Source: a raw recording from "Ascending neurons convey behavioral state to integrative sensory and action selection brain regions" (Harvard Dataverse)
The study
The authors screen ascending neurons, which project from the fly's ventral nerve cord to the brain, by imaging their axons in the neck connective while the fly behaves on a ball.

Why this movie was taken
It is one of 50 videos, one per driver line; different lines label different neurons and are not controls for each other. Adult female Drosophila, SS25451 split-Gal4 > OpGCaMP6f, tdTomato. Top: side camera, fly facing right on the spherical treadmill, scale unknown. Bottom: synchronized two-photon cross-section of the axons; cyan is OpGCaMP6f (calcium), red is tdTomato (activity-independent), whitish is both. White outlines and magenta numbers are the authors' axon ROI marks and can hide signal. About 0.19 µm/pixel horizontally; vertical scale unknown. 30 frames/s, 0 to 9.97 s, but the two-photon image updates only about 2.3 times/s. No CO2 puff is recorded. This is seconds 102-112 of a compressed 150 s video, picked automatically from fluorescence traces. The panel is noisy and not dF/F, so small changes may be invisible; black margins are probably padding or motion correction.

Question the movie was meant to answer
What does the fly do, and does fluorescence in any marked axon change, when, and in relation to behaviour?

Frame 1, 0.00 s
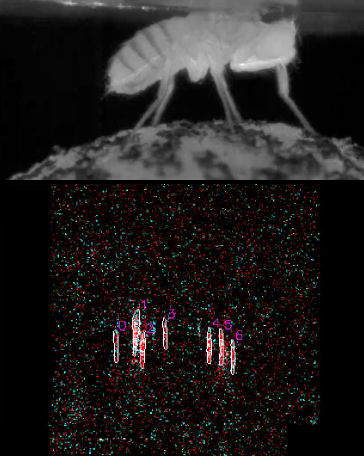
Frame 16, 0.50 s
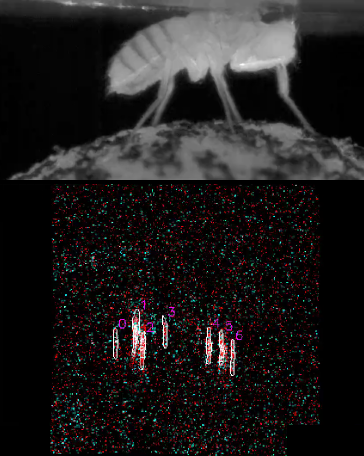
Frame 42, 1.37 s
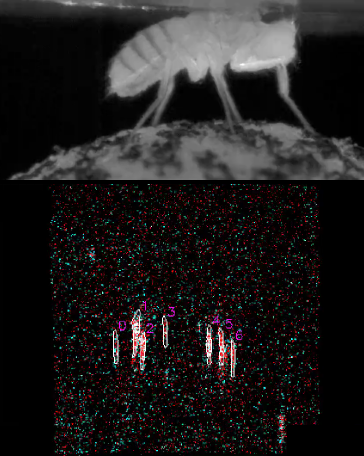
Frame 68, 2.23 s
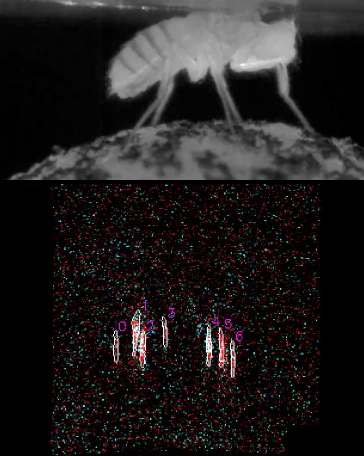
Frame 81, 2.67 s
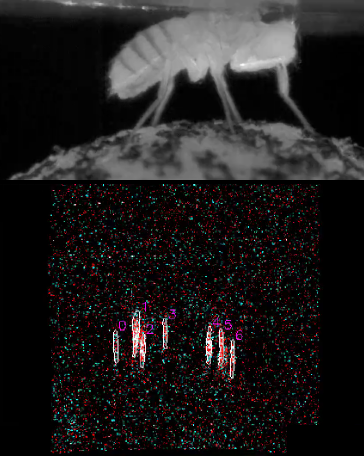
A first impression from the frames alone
Axon 4 gains calcium as a seconds-long ramp while the fly stands. Frames: by the notes' measurements, OpGCaMP6f in axon 4 rises from the first second to about twice its opening level by about 5.3 s. Its tdTomato changes by less than a tenth on average, axon 5 stays tdTomato-dominated, and the feet stay planted. Known: GCaMP6f responds within a fraction of a second, so sensor kinetics alone would not make so slow a ramp. Inference: firing rate drifts upward, through accumulating input, release from inhibition after an event before the clip, or slow neuromodulation. An ascending axon that ramps without leg movement would not be reporting steps; it could carry elapsed rest, a held posture or an internal state. A slow focus drift remains the main competing explanation.

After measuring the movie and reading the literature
Two neck axons slowly brighten in standing fly
In one ten-second excerpt from one standing fly, two of seven marked nerve fibres, one in each half of the neck, slowly brighten in a calcium sensor; the fly also lowers its abdomen meanwhile, but tests gave no sign that the two are linked.

What could not be tested comes first. There is one fly, one ten-second episode and a compressed, contrast-set rendering. Raw ratios, the time before the clip, and any second rest onset or second SS25451 fly are unavailable. The cause of the ramp is therefore untested.

What is seen: 2 of 7 marked axons, 4 and 2, brighten in OpGCaMP6f, about 1.9- and 2.0-fold in display units by the end. The other five have slopes at least eight times smaller. The reader correctly saw axon 4 rise beside a flat axon 5, but missed axon 2 in the other group and that both keep climbing after 5.3 s. They may be a left-right pair; after detrending they share no significant fluctuation.

Evidence against a purely calcium reading deserves equal space. tdTomato also rises in exactly these two ROIs, at roughly a fifth to a quarter of the green slope; pixels clip increasingly; and well outside axon 4's outline red rises in similar proportion to green, though not significantly. Image margins drift with the ramp, a relation that disappears after detrending. Centroid stability is weak evidence because the outlines anchor it. I still think real calcium likely, at 80-85%.

The fly's feet stay planted apart from a small shift at 6.5 s, but its abdomen lowers for 3-4 s, holds and drops again near 9.4 s. I first weighted an abdomen link heavily. It does not survive: 67% and 87% of random rising traces match axons 4 and 2 as well as the abdomen does, other flies' abdomens correlate almost as strongly, residuals are unrelated for both axons, and calcium rises while the abdomen holds. Coincidence in time is all that remains.

Could excerpting or processing make it? The window was selected on fluorescence, which favours a large excursion and can make an ordinary fluctuation look like a special ramp. Contrast scaling and clipping distort its size and time constant. Registration, resizing and outlines could add a little; none readily gives a twofold rise in two ROIs only. The 2.3 images/s rate hides faster events within the trend.

None of four other movies shows a comparable ramp, but they are other lines and only one fly is still, so recurrence is untested.

Nearest is the source paper (PMC10076225): proboscis-extension ANs that ramp and rest ANs that signal resting. SS25451 is not named in the text found, and figures that may plot it were unavailable. What is left as new is one instance of a slow two-axon ramp in this line. Elapsed rest, posture or internal state are guesses.

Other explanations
1. Abdomen posture or a shared drive (about 20%; lowered from 40%). For: abdomen lowers as the ramp starts; low-passed abdomen height gives r=0.96 (axon 4) and 0.94 (axon 2), dorsal edge. Against, all a check unless stated: 67% (axon 4) and 87% (axon 2) of 500 random rising traces fit at least as well; abdomen traces from four unrelated flies reach |r| 0.88-0.93; residuals after exponential trends are unrelated (rho -0.01, p=0.95; 0.29, p=0.18); step-to-step changes unrelated (rho 0.19, p=0.39; 0.13, p=0.57); calcium climbs while the abdomen holds (abdomen -0.04 px/s); no clear response to the 9.4 s drop, though only one image follows it.
2. Movement of tissue, focus or ROI tracking (about 10-15%). For: red rises in the two ramping ROIs; bottom image margin correlates with both (rho -0.65, -0.68). Against: margin relation vanishes after detrending (0.20, p=0.34; -0.13, p=0.53); neighbours lack the ramp. The <1 px centroid stability is weak evidence because the fixed outlines and windows anchor the centroid; its sensitivity was not tested. Drift along the axon (out of the x-z plane) should change both channels.
3. Green-to-red bleed-through or more outline overlap could explain the small red rise: untested.
4. Clipping or display scaling as the whole cause (<5%): early core values are largely unclipped and already rising; scaling would affect all ROIs.
5. Sensor accumulation under steady firing: authors' half-life range is 0.2-0.95 s, shorter than 3.7-6 s, but axonal calcium build-up is not excluded and firing was not measured.

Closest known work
PMC10076225 (opened; source, nearest): PE-AN activity ramps slowly over proboscis-extension trains, best predicted by integrating over >10 s; rest ANs (SS27485) are predicted by resting; some AN pairs are synchronous. Same: slow ascending-axon calcium in standing flies, same method. Differs and left as new: only that 2 of 7 ROIs in one SS25451 excerpt ramp with no proboscis train identified from one camera.
PMC10356611 (opened, passages): oviDN calcium drifts over seconds to minutes and peaks just before the abdomen bend for egg laying. Same: slow calcium near abdomen movement. Differs: descending neurons, egg-laying context, many events; here one episode and no demonstrated abdomen link.
PMC10713638 (opened, searched passages): abdominal-ganglion egg-laying neurons; no ascending-axon ramp found.
PMC8857180 (not opened; abstract): sustained SAG activity in virgin females. PMC6197219, PMC9411199 (not opened; abstracts): VNC imaging methods.

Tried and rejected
Abdomen link by low-pass fitting: rejected as evidence, random rising traces do as well. Step-to-step and residual coupling with abdomen: none. Shared fast fluctuations of axons 4 and 2: not significant. Global gain or bleaching: five ROIs without a comparable trend; the upper-field green rises only 10.6 to about 11.1 (rho 0.68). Image-margin motion: no relation after detrending for axons 4 and 2, although axon 5 correlated with the left margin (0.42, p=0.04). Frame-191 side-view change is diffuse over the whole image, probably a compression refresh; frame 196 is a small real shift. Centroid test: kept only as weak evidence. Bottom-left blob as focus marker: inconclusive (rho 0.37, p=0.08).

